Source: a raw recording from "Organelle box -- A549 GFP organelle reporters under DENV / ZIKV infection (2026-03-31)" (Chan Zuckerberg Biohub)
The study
Live A549 human lung adenocarcinoma cells, each well carrying one GFP-tagged organelle marker, were imaged in 3D every 6 h on a spinning-disk confocal, in two uninfected wells, one Dengue-infected well and one Zika-infected well. The collection allows organelles and cell shape to be compared across conditions.

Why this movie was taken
It is one of 17 uninfected fields with this marker (wells A6 and B6), and was not chosen for what it shows. Left: GFP-RAB11A, a marker for recycling endosomes, as a maximum projection that may not span the full cell depth; gamma 0.7, and the brightest parts can saturate. Right: label-free phase of the same field, one plane, reconstructed from brightfield. Virtual-stain channels are not shown. There are only 4 frames, at 0, 6, 12 and 18 h after the first frame; 0.352 µm per pixel. Contrast is fixed, with no correction for bleaching, drift or focus. Cells can move, divide or detach unseen between frames, and fields of one well may overlap. No virus was added to this well.

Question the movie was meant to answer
Without virus, what do the RAB11A signal and the cells look like over 18 h, as a baseline for the infected wells?

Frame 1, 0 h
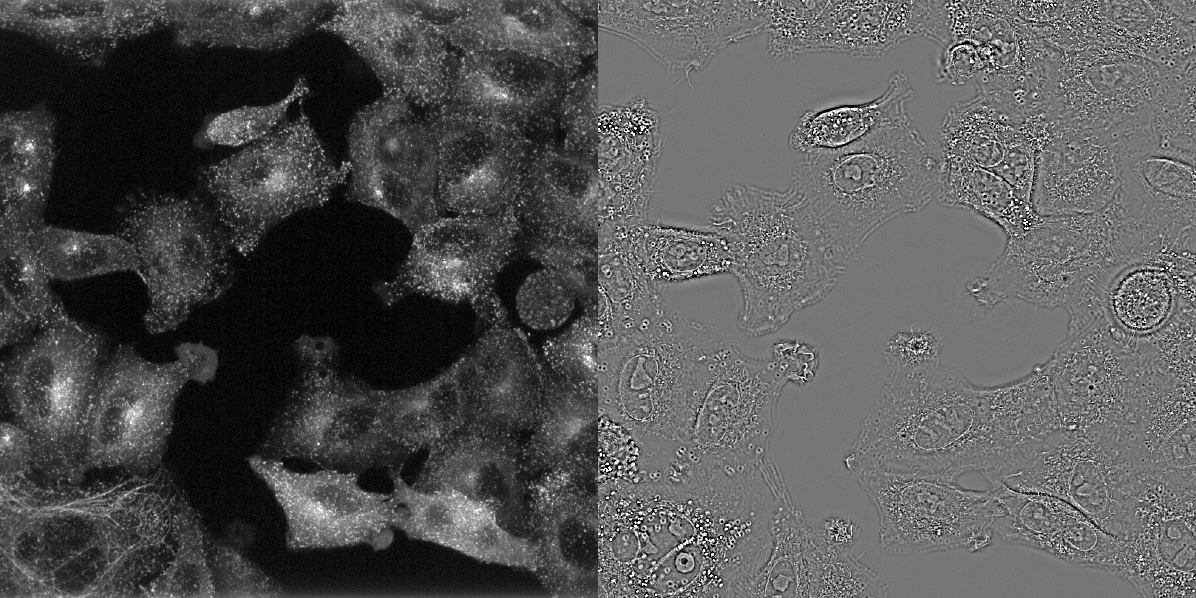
These A549 lung carcinoma cells are recycling membrane through endosomes marked by RAB11A, a small GTPase. In its GTP-bound form, RAB11A sits on recycling membranes and recruits effectors, including motor adaptors, that help return internalised receptors to the plasma membrane; after GTP hydrolysis it can be extracted back into cytosol. In many cultured cells these carriers gather along microtubules around the centrosome.

That layout is visible here: many cells hold a bright cluster beside a dim nucleus, with puncta scattered to the cell margin, while the diffuse haze is probably cytosolic RAB11A plus vesicles too small to resolve. Two adjoining cells beside the lower gap, one with a single nucleus and one with two, are brighter throughout, most likely from higher expression, so brightness alone does not measure recycling. One giant, granule-rich cell holds two or more oversized, tightly packed nuclei and shows a filamentous network instead, perhaps tubular endosomes or RAB11A lying along cytoskeletal tracks. It has probably replicated its DNA without dividing.

The sheet is incomplete, leaving about a third of the field as open substrate, and spread cells border it with thin, ruffled margins. One sharply rounded cell lacks both a perinuclear cluster and a nuclear outline, carries dispersed signal and is ringed by fine retraction fibres. It is probably in mitosis, though chromosomes are not clear and detachment remains possible. With no virus added, the series will show how much endosome layout, cell shape and cell number vary on their own.

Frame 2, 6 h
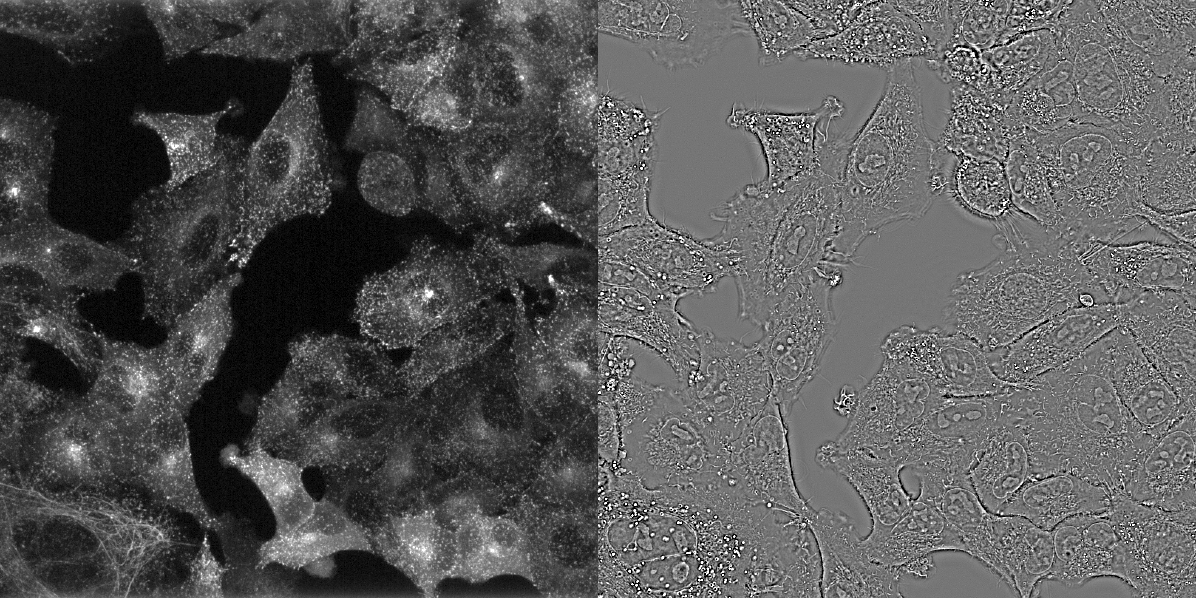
The cells are dividing and crawling into free substrate, and the sheet is closing without any virus present. Open substrate has fallen from about 32% to 21% of the field. Cells beyond the central gap have advanced into it, while on its opposite side a newly elongated cell links two separate groups, leaving small enclosed holes. Migration and spreading are probably driven by actin at the free margins.

The strongly expressing pair gives the best sign of division. Where one such cell with a single large nucleus lay, two smaller cells now share a sharp border, each with its own smaller nucleus and RAB11A cluster, so it has very probably divided and passed its high expression to both daughters. The rounded cell is also gone; two slender cells with sharp edges flank its place and could be its daughters. Another rounded cell, with retraction fibres and dispersed signal, has appeared at the gap margin, probably in mitosis.

RAB11A endosomes keep their general layout but vary between cells. One cell facing the gap holds a compact, bright cluster with puncta reaching its margin, perhaps carriers gathered near a centrosome. An elongated cell bordering the gap has coarse puncta packed into its tip, which might be local delivery or a retracting tail. The filamentous network persists in the giant, granule-rich cell, so it lasts at least six hours there.

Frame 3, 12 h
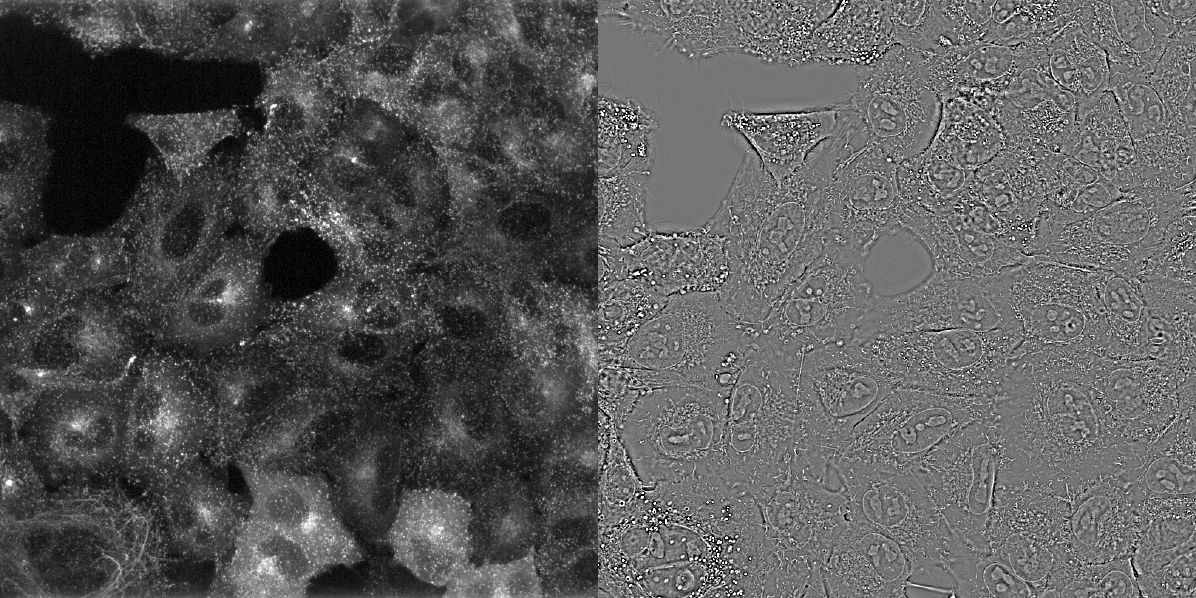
The cells have nearly sealed the central gap, leaving one smooth-edged round hole about 25 µm across and a sliver among the strongly expressing cells. Open substrate has halved to about 10% of the field. Cells now occupy the substrate that separated the groups on either side, and the small enclosed holes have closed too. Crawling and spreading clearly contribute, but the sheet also appears to hold more nuclei than before, so division or entry from outside the field is probably adding cells. The round hole could reflect a contractile actin cable, but actin is not labelled. The upper-left gap has lost only about a tenth of its area, and the small granular cell bordering it is stretched into a triangle with inward-curving free edges, suggesting tension between its attachments.

RAB11A endosomes remain punctate, with perinuclear clusters in many of the newly joined cells, so closing the sheet has not dismantled the recycling compartment. Dense, coarse puncta crowd one flank of the hole more than the rest of its rim, so they look like a property of those cells rather than of every closing edge. Across the hole, a cluster sits beside two nuclei with separate outlines: a binucleate cell, probably the elongated cell that linked the groups earlier, since one nucleus carries the same pair of round nucleoli.

The second rounded cell has been replaced by flattened cells, which fits division without proving it. The filamentous network still persists.

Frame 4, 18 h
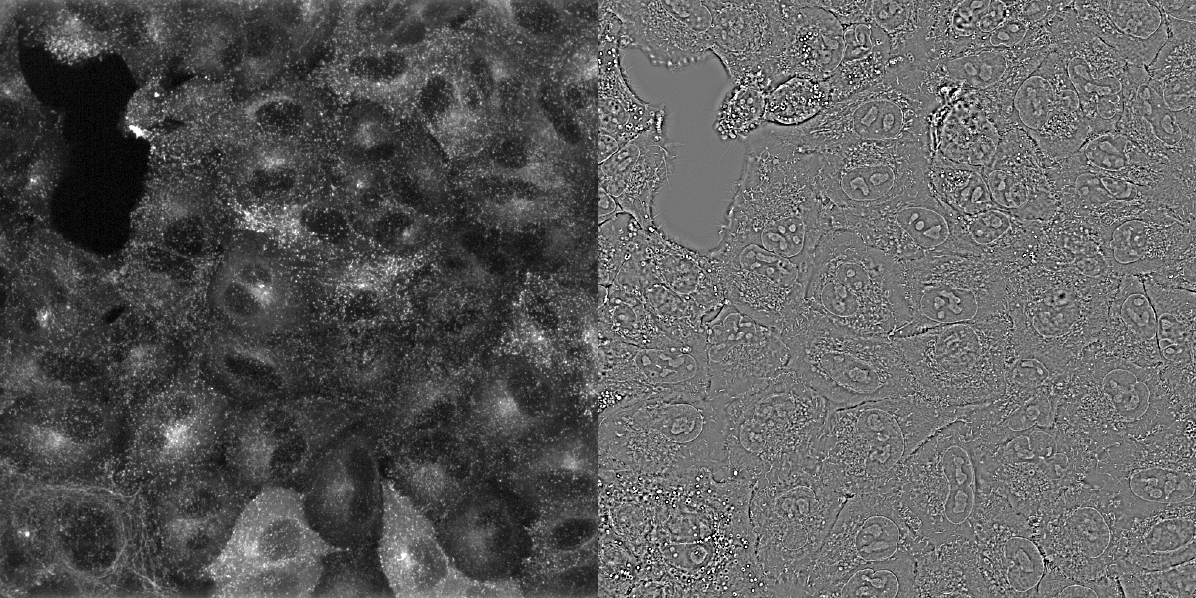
The cells have finished sealing the central gap: intact sheet now covers the round hole's place. The binucleate cell has shifted roughly 14 µm toward that spot with its RAB11A cluster still beside both nuclei, so crawling probably helped close the hole; this neither requires nor excludes an actin cable. The upper-left gap has lost about two fifths of its area, mostly because cells filled its two ends. Close to 70 nuclei now lie in view against roughly 40 at the start, so the sheet has gained cells by division, entry from outside the field, or both.

The stretched triangular cell is no longer recognisable. Two compact cells packed with similar coarse granules touch each other near its place, and the one at the gap edge carries an intense patch of RAB11A signal confined to its tip. Division of the triangular cell would explain the pair, but contraction beside a granular neighbour is possible, as is stress or death.

Elsewhere the recycling compartment persists, though individual cells differ: some keep one perinuclear cluster, while others near the closed hole and at the right carry dense, coarse puncta. The brighter lower cells remain distinct from dim neighbours, and the filamentous network is fainter but present. As a baseline, uninfected cells vary widely in endosome layout while filling the substrate and growing in number, so infection effects need population comparisons.

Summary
RAB11A marks endosomes that return internalised membrane and receptors to the cell surface. In other cultured cells, motors gather these carriers near the centrosome, matching the perinuclear clusters and scattered puncta that many of these A549 cells show. At 0 h the cells form a broken sheet with ruffled margins facing open substrate, about a third of the field. By 6 h cells have advanced into the central gap and an elongated, probably binucleate cell links two groups. By 12 h little but a smooth round hole, about 25 µm across, remains in the centre; by 18 h it is closed, the upper-left gap has narrowed, and about 5% of the field is open. Visible nuclei rise from roughly 40 to nearly 70, faster than covered area grows, so added cells as well as crawling filled the gaps. No division was caught in progress, but one strongly expressing cell was replaced by two by 6 h, and rounded cells with dispersed RAB11A and retraction fibres at 0 and 6 h were probably mitotic. Throughout, the recycling compartment stayed punctate and often perinuclear, while its compactness, coarseness and brightness differed widely between cells.

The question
The movie answers this partly. All four frames show the baseline layout: puncta across the cytoplasm, often with a perinuclear cluster, plus a diffuse haze. Mean RAB11A signal over the cell-covered area changed by only about 5%. Uninfected cells increase in number, fill most of the substrate and pack more closely, so crowding alone could alter apparent endosome layout. Coarse puncta, filamentous signal, cell rounding, multinucleate cells and very bright cells all occur without added virus, so none alone indicates infection; three other uninfected fields, two of them from the other well, also show coarse puncta and gap filling. A few fields cannot set normal frequencies, six-hour gaps hide divisions and deaths, and a projection without bleaching correction cannot give recycling rates. Matched infected fields are needed.

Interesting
1. A giant, granule-rich cell with two or more oversized nuclei keeps a filamentous RAB11A network at all four times, fainter at 18 h. It could be tubular endosomes, carriers along the cytoskeleton, or a tag artefact in a polyploid, stressed or senescent cell. Its persistence is clear; its cause is not. Co-label tubulin, vimentin and endogenous RAB11, apply nocodazole, and stain for senescence.

2. Cells on one flank of the closing hole carry dense, coarse puncta at 12 h, and similar puncta lie in that region at 18 h. Recycling there might supply integrins or cadherins for migration and new junctions: in A549 cells, depleting the RAB11 effector RCP slows movement and impairs N-cadherin return to the surface [PMC5739595]. Yet the rest of the rim has fewer such puncta, so these cells may simply differ. Image every few minutes with cargo reporters, and deplete RAB11A during closure.

3. One binucleate cell holds a single RAB11A cluster beside both nuclei, probably the same cell from 6 to 18 h as it crawls into the closing gap. A shared centrosomal region is plausible. Failed abscission can leave two nuclei, and loss of RAB11A makes this commoner in HeLa cells [PMC8933627], but nothing here shows how this cell arose. Stain DNA, nuclear lamina and pericentrin in 3D, and compare binucleate frequency with untagged cells.

